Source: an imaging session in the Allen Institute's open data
# Fast motion quiets most cells in a column of visual cortex but drives a group in one thin band

A high-contrast pattern racing across the screen ought to be a strong stimulus for visual cortex. In this mouse it turned most of the recorded cortex down. Of 2,317 neurons in one column of primary visual cortex (V1), 62% lowered their calcium signal when stripes drifted past at 8 or 15 cycles per second, and only 16% raised it. Most of the excited cells lay in two neighbouring imaging planes, at nominal depths of 193 and 231 µm. About 40 µm below them lay the most thoroughly suppressed population in the column.

Slow motion showed little of this division: it excited cells at every depth. This piece of cortex therefore seems to work in two ways. Slow motion engages the whole column. Fast motion is carried mainly by sharply tuned cells in a middle band and a smaller deep group, while the ongoing activity of the rest falls.

## The circuit and the experiment

Visual signals reach V1 from the thalamus, whose axons end most densely in layer 4 and lower layer 3. They contact excitatory cells and also fast inhibitory interneurons, so excitation arrives with inhibition close behind. The cortex passes on only part of what it receives. In anaesthetised mice, V1 prefers slower drift rates than the thalamus, whose cells peak near 3–4 Hz (Camillo, Ahmadlou and Heimel, 2020).

The mouse was a five-month-old male whose neurons, excitatory and inhibitory alike, made the calcium indicator jGCaMP8s, tethered to ribosomes to keep it in cell bodies. A two-photon microscope followed eight stacked planes, each 400 µm square, from 42 to 308 µm deep, about 11 times a second for an hour. Activity is given as ΔF/F, the percentage rise in fluorescence above a cell's baseline. Zero does not mean that a cell is silent. "Excited" and "suppressed" are relative to the grey screen between gratings.

Layers can only be judged from appearance. The top plane held just 68 cells, as expected of layer 1. The planes at 82–161 µm, called the upper layers here, are probably layer 2/3. Those at 193–270 µm held small, crowded cells suggestive of lower layer 3 and layer 4. At 308 µm the cells were sparser and larger, about 15 µm across rather than 13, and may mark the top of layer 5. The four deepest planes could lie some 45 µm deeper than their labels.

The mouse watched passively, free to run on a disc, which it did for 8% of the time. Gratings drifted in eight directions for two seconds each, separated by one second of grey, and an occasional trial stayed grey. Two blocks varied contrast from 5% to 80% at 1 Hz. Two others varied drift rate from 1 to 15 Hz at 80% contrast. Six minutes of grey divided the session. "Fast" below means 8–15 Hz, or 200–375 degrees per second. Grating onsets are placed one second earlier than logged, as the cells' responses require in all four blocks.

## 1. Fast motion picks out a band

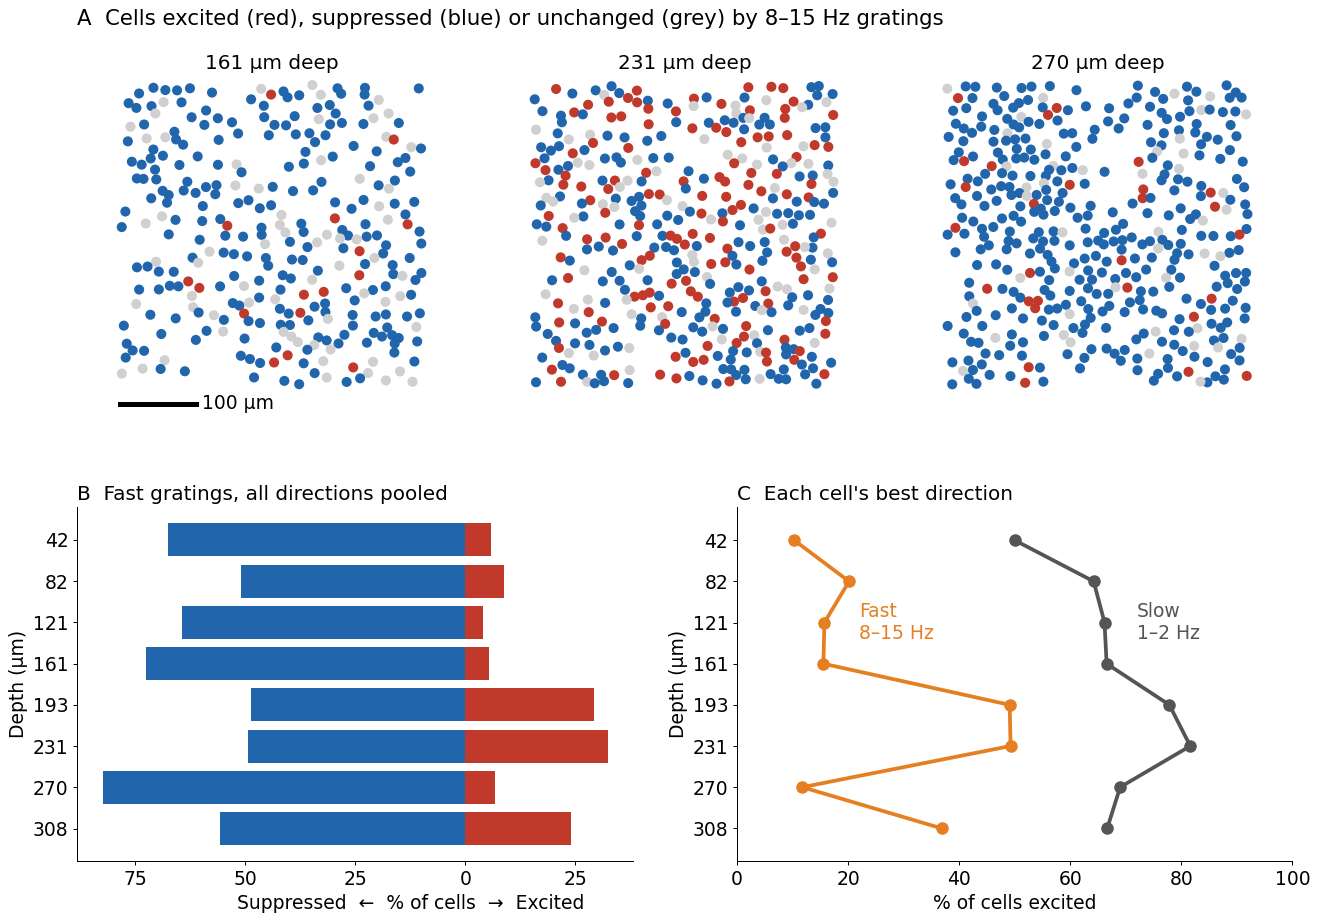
With the mouse still and all directions pooled, fast gratings excited 31% of the 742 cells at 193–231 µm, called the band from here on. They excited only 6% of upper-layer cells and 7% of cells at 270 µm (panels A and B). A second, smaller concentration appeared at 308 µm, where 24% were excited.

Pooling directions can hide a narrowly tuned cell, but the band remained when each cell was given its best direction, chosen in one block and tested in the other (panel C). Fast gratings then excited 49% of band cells, against 17% above and 12% just below. Slow gratings of 1–2 Hz excited 80%, 66% and 69%. The band's neighbours were thus perfectly able to respond, provided the motion was slow.

Among band cells with a reliable excitatory response, 30% responded best at 8 or 15 Hz, compared with 9% in the upper layers and 5% at 270 µm. These cells were unlikely to be mainly fast-spiking interneurons, which are usually broadly tuned, because 82% of them responded at least three times more to their best orientation than to the one at right angles. They were scattered among the other cells without forming patches. The arrangement was also stable: cells' responses to fast gratings correlated at 0.94 between blocks 34 minutes apart.

A plausible explanation is that the band receives strong, direct thalamic input and inherits the thalamus's ability to signal fast motion. Its excited cells reached half their response about 65 ms after onset, which fits. The sharp lower border is the surprise. If the cells at 231 and 270 µm both belong to layer 4, that layer has two functionally different tiers here. The border could instead separate two layers, and this session cannot say which.

## 2. The rest of the column falls below its resting activity

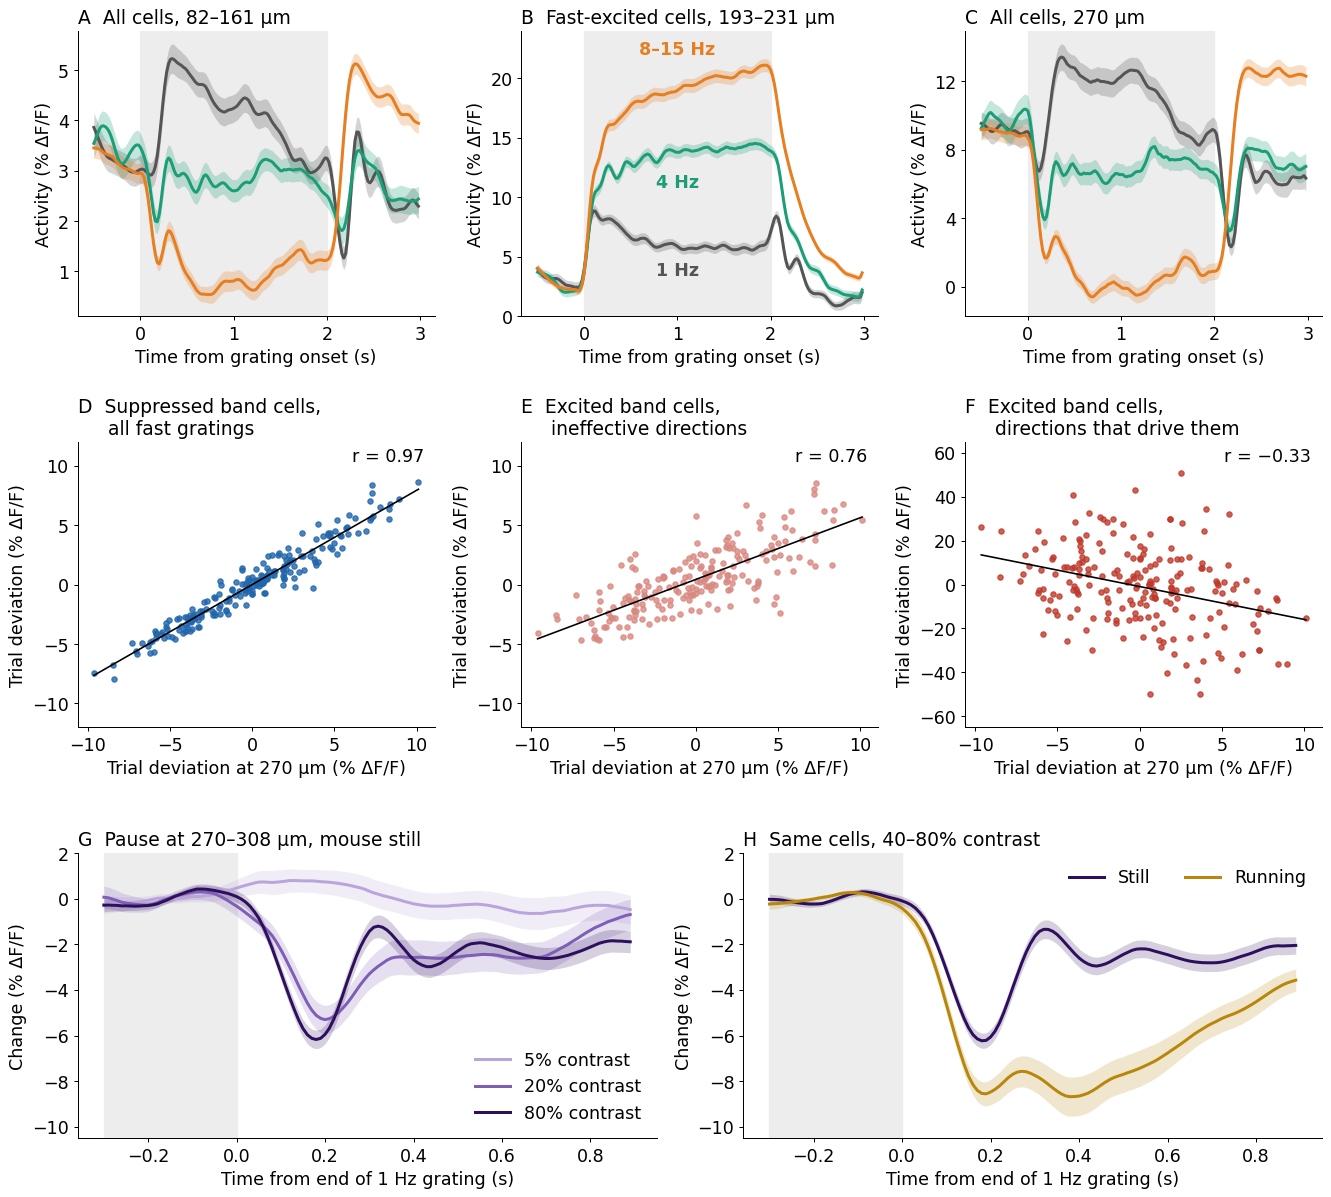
Fast gratings suppressed 64% of upper-layer cells, 49% of band cells and 82% of cells at 270 µm. By comparison, 1 Hz gratings of the same contrast suppressed 12% of all cells and excited 31%. At 270 µm, mean activity fell from 9% ΔF/F to under 1%, reaching halfway in about 105 ms. It stayed low for the full two seconds and overshot when the grating ended (panel C; shading marks the grating). Upper-layer cells followed the same course on a smaller scale (panel A), while the band's excited cells kept climbing (panel B). Within the band, gains and losses roughly cancelled, leaving its mean near the 7% seen on grey trials.

The drop was more than the fading of a previous response. Cells at 270 µm sank to nearly the same level whether the preceding grating had been slow or fast, and 72% were less active than on trials when the screen stayed grey. Nor was it stray light from surrounding tissue. Between 78% and 90% of them were suppressed whether that background was fully subtracted or left in. Inferred firing gave smaller fractions: 64% at 270 µm, about a quarter in the upper layers and a third of the whole column. The count is therefore less secure for the dim upper cells.

Drowsiness does not account for it either. The drop was largest when the cortex had looked most alert beforehand, because the cells had further to fall. It also appeared on all six fast trials during which the mouse was walking or running.

Feedforward inhibition is a plausible cause. In rabbit V1, fast-spiking layer 4 interneurons collect input from nearly all nearby thalamic axons, whatever their tuning (Bereshpolova and colleagues, 2020). If such cells keep responding at rates where excitation between cortical cells fails, only neurons with strong thalamic drive of their own would stay active. That is a hypothesis, since calcium cannot distinguish added inhibition from withdrawn excitation.

## 3. The suppressed cells vary together, and strongly driven cells move against them

Suppression was sometimes broken. During fast gratings the 270 µm population spent about 70% of its time at a level it reached only 5% of the time on a grey screen. Yet on 40–45% of trials it burst briefly back to its usual resting activity.

These trial-to-trial variations were shared across depths. On repeats of the same fast grating, mean activity at 270 µm correlated at 0.93 with that of the upper layers and at 0.97 with that of the band's suppressed cells (panel D). The band's excited cells behaved in two opposite ways, which cancelled on average. When the grating moved in a direction that did not drive them, they too followed the 270 µm population (0.76, panel E). When it drove them strongly, they tended to move against it (−0.33, panel F), so that larger responses came with deeper suppression. Both relations held in inferred firing, and a shared optical disturbance would hardly change sign with the direction of drift.

The opposition depended on speed. When slow gratings drove the same cells strongly, they varied with the 270 µm population (0.56), as they did from moment to moment on a grey screen (0.45). They were also the quieter group at rest, averaging 5% ΔF/F against 12% for their suppressed neighbours, though a fall is easier to detect in an active cell.

One reading is that most cells ride on activity that the cortical network sustains collectively, and that this activity collapses and reignites as a whole. A cell well matched to a fast grating could run on outside input when it collapses. Such cells may even help to suppress the rest through local interneurons. Alternatively, variation in the incoming signal may strengthen excitation and suppression together.

## 4. The end of a slow grating leaves a pause

When a slow grating vanished, activity dipped throughout the column. After 1 Hz gratings of 40–80% contrast, 67% of all cells dipped and only 1% rose. At 270–308 µm, with the mouse still, activity fell by 6–7 percentage points, reached its minimum 200 ms after the grating ended, and had largely recovered by about 320 ms (panel G). The dip appeared on 88% of trials. It was absent at 5% contrast, slight at 10% and nearly full-sized at 20%. A smaller dip came about 150 ms after such gratings appeared.

The timing resembles one cycle of the 3–6 Hz rhythm that dominates V1 in awake, immobile mice. That rhythm is strongest in layer 4, vanishes with movement and often follows the end of a stimulus (Senzai, Fernandez-Ruiz and Buzsáki, 2019). On 29 running trials, 20 of them from the session's first minutes, the fall was at least as deep, but the quick rebound was missing and activity stayed low for over half a second (panel H). The fall therefore does not need a resting animal, although the rebound may belong to the resting rhythm. Perhaps the abrupt change of image sends a volley through the thalamus that is followed by widespread inhibition. As a guess, fast gratings hold the cortex down by renewing that volley before it can recover.

## 5. Band cells keep their orientation at high speed but lose much of their direction

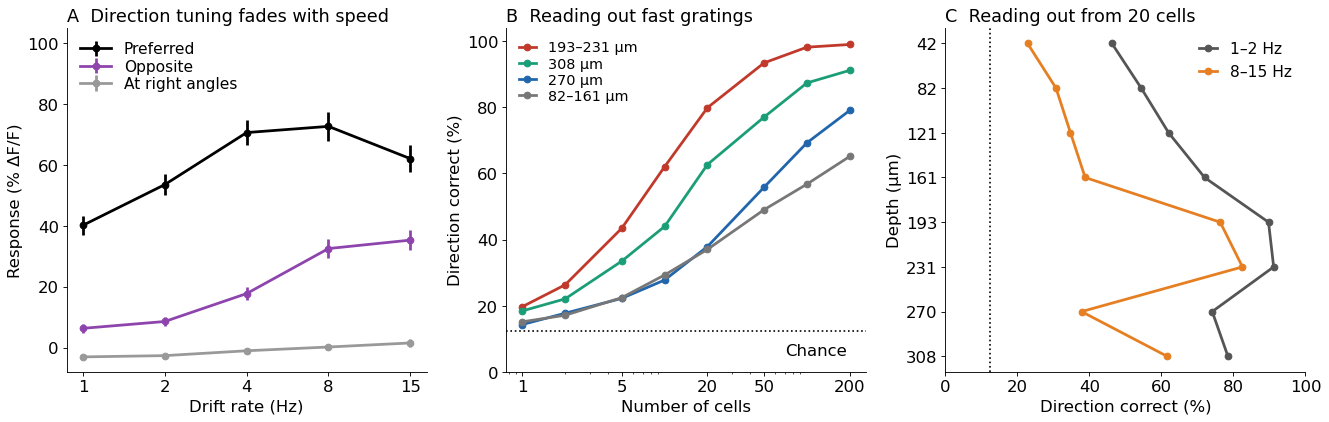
Band cells were the most direction-selective in the column. On an index where 0 means equal responses to opposite directions and 1 means a response to only one, their median was 0.79. The medians were 0.45 in the upper layers, 0.69 at 270 µm and 0.28 at 308 µm.

That selectivity depended on speed. In 141 band cells that responded at both 1 and 15 Hz, the median index was 0.86 at 1 Hz, 0.69 at 4 Hz and 0.31 at 15 Hz. It fell in 82% of them. In these cells, chosen for responding at high speed, the preferred response grew from 40% to 62% ΔF/F, but the response to the opposite direction rose far more steeply, from 6% to 35% (panel A). Across all band cells that responded at 1 Hz, the preferred response instead fell by about a third, while the opposite one still more than doubled. Gratings at right angles remained ineffective at every speed, so the cells had not simply become more excitable to everything.

In mouse layer 4, direction selectivity can arise where brief and sustained thalamic inputs from slightly different positions converge on one cell (Lien and Scanziani, 2018). Orientation then depends on where the inputs lie, and direction on their relative timing. A timing difference suited to slow motion should work poorly when a whole cycle lasts 67 ms, while the spatial layout stays the same. These cells behave as that scheme would suggest. Saturation of the indicator is an unlikely cause, because selectivity fell as far in cells whose preferred response shrank.

## 6. Twenty band cells say more about fast motion than two hundred above them

Despite that loss, a few band cells were enough to identify which of eight directions a fast grating took. With a linear readout trained on one block and tested on the other, 10 randomly chosen band cells were right on 62% of trials, 20 on 80% and 50 on 93%. Chance is 12.5%. Twenty upper-layer cells managed 37%, and even 200 reached only 65% (panel B).

Signal quality may explain part of the upper layers' disadvantage, since their responses were smaller at all speeds. It does not explain the step at the band's lower edge. Twenty cells at 270 µm identified slow directions on 74% of trials but fast ones on only 38%. Twenty cells at 231 µm scored 91% and 82% (panel C). Fast-motion information reappeared at 308 µm, where 20 cells scored 62%. Those deep cells may have their own thalamic input or may listen to the band, whose excited cells varied with them from trial to trial (0.62).

## 7. Contrast redistributes activity without adding to it

In the resting mouse, raising contrast sixteen-fold did not make the column more active. Averaged over cells and directions, activity at 5% and at 80% contrast was 4.5% and 3.8% ΔF/F in the upper layers, 8.8% and 6.7% in the band, and 11.7% and 8.8% at 270 µm. The activity became more specific instead. The share of cells whose response depended on direction of drift rose from 28% to 68%. This resembles normalisation, in which inhibition grows with input, so that well-matched cells gain at the expense of the others.

Even the faintest gratings were well represented. At 5% contrast, 100 random cells identified the direction on 66% of trials and the whole population on 90%. At 80% contrast, 100 cells reached 99%.

Of 1,302 clearly responsive cells, 10% responded significantly more at 10–20% contrast than at 80%. Millman and colleagues (2020) found low-contrast cells concentrated in layer 2/3. Here they were no commoner in the upper planes (7–11%) than in the deeper ones (7–16%). The criteria differ, and this mouse seldom ran, which in that study strengthened upper-layer responses to low contrast.

## 8. Running steadies the column and recruits its top and bottom

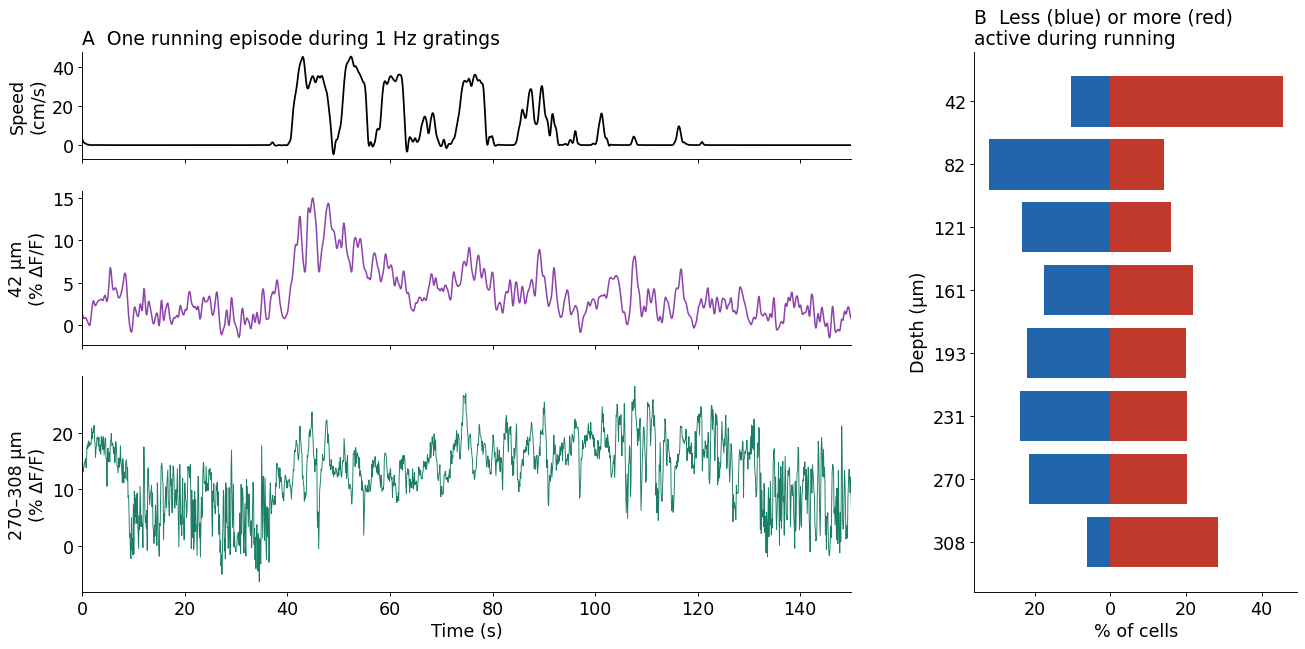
While the mouse sat still, the deep cells often rose and fell together several times a second. Running largely removed this flicker (panel A). Shared fluctuations at 1–5 Hz shrank from 3.3% to about 1.2% ΔF/F during gratings, and from 2.1% to 0.8% on a grey screen. This matches the familiar shift of cortex into a desynchronised state with arousal, although no pupil record was available to confirm it.

Individual cells went both ways (panel B). From 82 to 270 µm, 19% were more active during running and 23% less. The two ends of the column were more one-sided: 46% rose and 10% fell in layer 1, and 29% rose and 6% fell at 308 µm, though the deep rise appeared in only two of the three main episodes. Within the band, running tended to favour the cells that fast gratings suppressed (28% up, 17% down) over those they excited (11% up, 27% down), even with no fast gratings on the screen.

Layer 1 cells were the worst reporters of direction but, by a modest margin, the best reporters of running. Twenty of them ranked a running second above a still second 94% of the time in episodes the readout had not been trained on, against 81–87% for 20 cells from other depths. Layer 1 neurons are known to be inhibitory and to lie among long-range and neuromodulatory axons, a likely source of this signal. Light leaking from the bottom plane, which was imaged simultaneously, is an unlikely source, because the tissue between the layer 1 cells did not brighten.

## How far this reaches

All of this comes from one column in one mouse, tested with one stripe width and with cell types unidentified. The band rests on two planes, and running on three main episodes. Within those limits, the measured result is firm: the same fast stimulus drove a third of the cells at one depth and suppressed four-fifths of those about 40 µm below. The thalamic and inhibitory explanations remain proposals. They predict that the fast-excited cells receive unusually strong thalamic input, and that fast-spiking interneurons near them stay active throughout a fast grating while most of the column is quiet.

